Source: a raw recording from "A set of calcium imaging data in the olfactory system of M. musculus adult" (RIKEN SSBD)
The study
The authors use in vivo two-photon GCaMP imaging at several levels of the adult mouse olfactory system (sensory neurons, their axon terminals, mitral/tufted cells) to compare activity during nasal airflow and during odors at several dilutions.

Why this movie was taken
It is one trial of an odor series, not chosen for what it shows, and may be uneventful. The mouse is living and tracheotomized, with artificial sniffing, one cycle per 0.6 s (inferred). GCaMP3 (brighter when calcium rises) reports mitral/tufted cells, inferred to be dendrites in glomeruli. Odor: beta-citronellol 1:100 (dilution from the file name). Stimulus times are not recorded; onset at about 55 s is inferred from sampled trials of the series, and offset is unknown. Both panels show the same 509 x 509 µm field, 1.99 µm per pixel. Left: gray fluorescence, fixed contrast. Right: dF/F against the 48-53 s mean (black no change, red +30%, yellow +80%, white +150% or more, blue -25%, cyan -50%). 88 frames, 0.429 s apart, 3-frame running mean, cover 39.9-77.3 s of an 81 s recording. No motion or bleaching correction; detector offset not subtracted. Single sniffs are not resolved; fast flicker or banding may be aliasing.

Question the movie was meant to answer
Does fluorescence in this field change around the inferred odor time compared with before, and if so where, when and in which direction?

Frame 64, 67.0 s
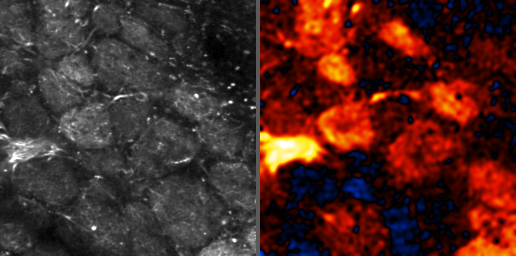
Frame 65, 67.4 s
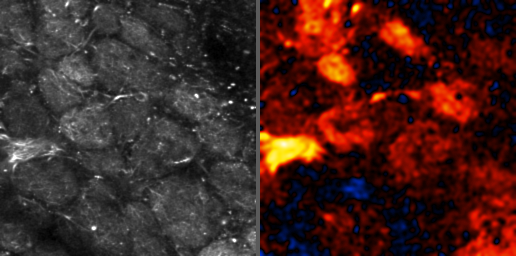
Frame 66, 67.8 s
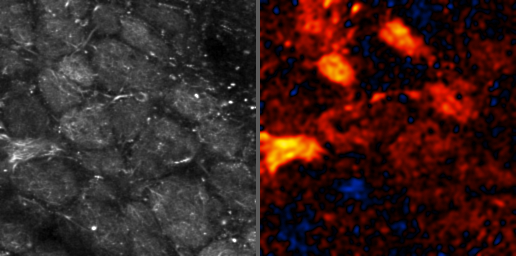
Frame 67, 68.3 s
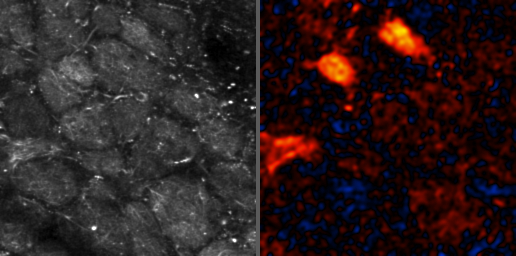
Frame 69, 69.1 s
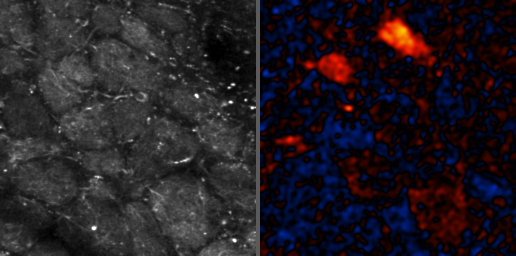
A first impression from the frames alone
Calcium rises in a holdout glomerulus as the rest of the field loses its response. Seen: between 67.8 and 68.3-69.1 s the elongated glomerulus gains signal slightly (about +45-50% to +55%, patches brightening in the close-up), reversing its slow decline since 64 s, while the left-edge, upper-left and central tufts fall steeply. The small glomerulus may brighten very slightly at 68.3 s before falling. Inference: the loss of lateral inhibition from silenced glomeruli could disinhibit tufts that still receive input, or this is an OFF component. A change in airflow when the valve switches is another possibility. The notes treat this only as holding on.

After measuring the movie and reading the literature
Bump at odor offset is not repeated
One slow glomerulus in a mouse's smell centre brightened briefly as its neighbours switched off, but this happened in 1 of 2 trials and a larger slow bump came before the switch-off in the other trial, so the evidence does not show release from inhibition.

What is missing comes first: there are two trials, no airflow or stimulus trace, no unaveraged frames and no sensory-axon recording. The cause of the bump is untested.

Most responding glomeruli in this field react to citronellol within about a second, sag, and fall together at 67.8-68.3 s. One elongated glomerulus near the top climbs slowly (half-rise 59.7 s), holds a plateau, and falls to half only at 71.7 s. The first reader saw it brighten as the others went dark and suggested release from lateral inhibition.

The brightening is real in this trial: 38.6% at frame 65, 47.8% at frame 67, 41.1% at frame 69. Both halves of the glomerulus rise together (r = 0.96), the surrounding ring does not, and neither drift nor ROI placement explains it. It is a transient, not a step. The small glomerulus named as a second example falls in both trials.

Is it special to the offset? One measure says it may be: it is the sharpest single-frame rise in either trial (10.6 against at most 8.0; 0 of 28 plateau steps reach it) and lies 2.6 plateau SD above the mean. Slower measures say less. A rise at frame 53, partly on the ramp, matches it over 2-3 frames, and the other trial has a larger trough-to-peak bump before offset (23.0 against 16.0).

The second trial of the same field weighs most. Its neighbours fall within a frame of the same time, but the elongated glomerulus peaks at frame 62 and declines through offset. The offset measure is +8.5 in one trial and -24.5 in the other, and frame-to-frame changes are uncorrelated (r = 0.03). So a rise at offset is seen in 1 of 2 trials. The first reader's condition of reproducibility fails; the condition that the rise lie within plateau variance is only partly met. A smaller rise peaks at frame 70 in the second trial. Peaks 6-9 frames apart would place one within five frames after offset in both trials about 42% of the time, so this coincidence is weak evidence for a jittered effect.

The 3-frame running mean blurs timing by about a frame and spreads a short event, but cannot create one.

What repeats, in 2 of 2 trials, is the late rise and prolonged decay. Slow facilitating and slowly returning responses are known for glutamate signals on mitral/tufted dendrites in glomeruli, with matching calcium (PMC8059884). This is one more example. The trial-varying bumps are not explained by anything I read. The source paper could not be read. I give a chance bump about 75%, disinhibition about 10%.

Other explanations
1. Release from lateral inhibition, about 10%. For: sharpest rise falls at the neighbours' drop; possible delayed equivalent in the other trial; three weak patches elsewhere go from slightly below baseline (-1.5 to -10.4%) to between -0.9 and +6.7% at offset in both trials. Against: 1 of 2 trials at that time, opposite sign in the other, comparable slow bumps before offset. The weak patches mostly stay near their baseline range, and one also rises in a baseline null window.
2. True OFF component here, about 6%. Same for and against; a jitter of about 1.3 s would be needed.
3. Airflow or pressure change at the valve, about 6%. Would be expected in more glomeruli and at a fixed time; no airflow trace exists to test it.
4. Noise, drift, display or neuropil artefact, about 3%. Against: halves, shifts, falling ring.
5. Sniff aliasing: plateau ripple at 0.65-0.67 Hz in 3 of 5 other responding glomeruli in the main movie and 4 of 5 in the other fits the inferred 0.6 s cycle; this glomerulus peaks at 0.34 and 0.23 Hz, from about 23 frames, so resolution is poor. Not excluded if the cycle differs; within the 75%.
The 3-frame running mean cannot make a bump from nothing. It spreads a short one over 3 frames, blurs timing by about 1 frame, and could hide whether this was one raw frame (implied raw change about +32 points over 3 frames).

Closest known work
Nearest, PMC8059884 (opened): glutamate signals on mouse mitral/tufted dendrites include slow facilitating rises and prolonged increases that return slowly after odor offset, and differ between glomeruli for one odor; calcium follows. Same: the envelope. Differs: glutamate sensor, shorter odor; no offset bump in the passages read.
PMC4219419 (opened): mitral cell bodies show slow rise and decay and occasional off-responses; none in almost 1000 tufted cell-odor pairs.
PMC3578271 (opened): OFF responses in juxtaglomerular neurons that track stimulus duration; other cell type.
PMC13684750 (preprint, opened): delayed responses to odor metabolites, but by 50-200 ms, not seconds.
PMC7073388, PMC4585128, PMC3610170, PMC6397952, PMC4672005, all opened: related timing, habituation, sniffing or concentration steps; no such bump in the passages read.
Patterson 2013 (odor afterimage) and Matsumoto 2009 (persistent mitral discharge) seen only as references in a check.
Left as new: one further example of a slow glomerulus, plus trial-varying multi-second bumps in it, whose cause is open.

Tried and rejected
Drift and ROI placement, noise and neuropil: rejected as causes. Small glomerulus by pixel: falls in both trials. Rank of the bump against plateau rises: went partly against my reading, so my earlier statement that equal bumps precede offset is narrowed to rises over 2 or more frames. Repeatable rises elsewhere: three weak patches, slightly below baseline before offset, one also present in a null window. Aliasing: not a simple fit. Not testable: axon terminals, airflow, unaveraged frames, further trials.

